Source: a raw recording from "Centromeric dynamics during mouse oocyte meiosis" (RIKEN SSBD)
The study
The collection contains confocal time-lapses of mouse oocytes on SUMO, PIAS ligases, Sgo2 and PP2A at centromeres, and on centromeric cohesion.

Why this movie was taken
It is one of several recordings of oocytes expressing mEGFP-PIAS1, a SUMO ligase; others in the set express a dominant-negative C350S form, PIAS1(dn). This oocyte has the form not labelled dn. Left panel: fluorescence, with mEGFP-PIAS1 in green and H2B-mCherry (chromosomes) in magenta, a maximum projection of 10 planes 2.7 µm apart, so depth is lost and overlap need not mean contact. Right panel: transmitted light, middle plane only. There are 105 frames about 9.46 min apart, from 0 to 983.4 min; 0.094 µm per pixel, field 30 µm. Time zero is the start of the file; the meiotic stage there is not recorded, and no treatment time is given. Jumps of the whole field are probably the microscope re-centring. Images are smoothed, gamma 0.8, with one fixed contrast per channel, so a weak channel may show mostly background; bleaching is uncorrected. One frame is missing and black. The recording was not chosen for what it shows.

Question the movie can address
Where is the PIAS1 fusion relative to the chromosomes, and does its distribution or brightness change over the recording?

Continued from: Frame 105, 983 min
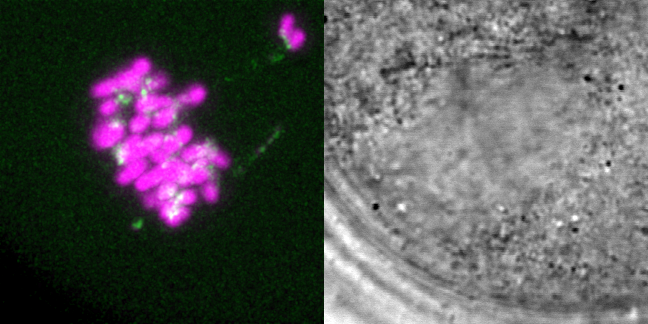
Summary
Meiosis halves the genome by separating homologs first and holding sister chromatids together for a second division. This oocyte began in prophase I, with chromatin wrapped around a large nucleolus. Its germinal vesicle broke down between 28 and 38 min, and its chromatin condensed into about 20 bivalents, which spread into a roughly round, belt-like array by 123–132 min. Bivalents then acquired a shared orientation before congressing, probably as the unlabelled spindle became bipolar, and formed a compact plate by 444 min. Anaphase I separated two sets between 492 and 501 min; the cortex bulged and furrowed by 511–520 min, although abscission was not seen. The chromosome set followed afterwards, probably the one retained by the oocyte, stayed condensed. Its dyads scattered by 624 min and reached a metaphase II-like plate by 785 min. That plate repeatedly loosened and rocked; of two outlying bodies, one rejoined it at 832–842 min and one never did. No anaphase followed by 983 min, consistent with CSF arrest or a checkpoint held by faulty attachments.

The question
The movie answers this well, except for the exact chromosomal site. At 0–28 min mEGFP-PIAS1 is nuclear and concentrated on chromatin. It is lost from the chromosomes at germinal vesicle breakdown, while cytoplasmic fusion then rises slowly. A diffuse chromosomal signal is hinted at from about 280 min, clear by about 400 min, and almost twice the surrounding haze at 492 min. After anaphase I it turns into spots on both sets; a separate band at 530–539 min is probably the spindle midzone. Patches surge to a peak at 596–615 min, fall to a low at about 700–720 min, then recover by 813–830 min and hold to 983 min. Steady haze and the recovery argue against bleaching. Two other oocytes with this fusion repeat the surge, dip and recovery, and a third repeats the surge. Two PIAS1(dn) oocytes show the fusion in the nucleus but no comparable chromosomal patches later, despite clear cytoplasmic signal, so patch formation probably needs the intact ligase domain. Many patches lie at dyad ends, but centromeric identity is unproven.

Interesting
1. PIAS1 forms threads beyond the chromosomes, including one about 6 µm long at 983 min and a dotted track toward the outlier. These could be stretched centromeric DNA or microtubule-bound protein. The threads are clear, their nature uncertain. CENP or major-satellite DNA labels, plus a tubulin label and brief nocodazole, would separate these.

2. One two-lobed outlier stays about 15–16 µm from the plate, with PIAS1 on its plate-facing side, while another, which probably left the plate at about 747 min, or its companion came back by 842 min. They may be chromosomes attached to one pole, one of them corrected. The movements are well supported, their cause is not. Kinetochore and microtubule staining would test attachment; comparison with uninjected and more PIAS1(dn) oocytes would test whether the fusion contributes.

3. Chromosomal PIAS1 peaks about 100 min after anaphase I and dips as the meiosis II plate forms. Sequence and reversal are secure; the cause is a guess, perhaps the brief fall in CDK1 activity or a change in SUMO targets. Photobleaching recovery on chromosomes through this window, with CDK1 or SUMO E1 inhibition, would test it.

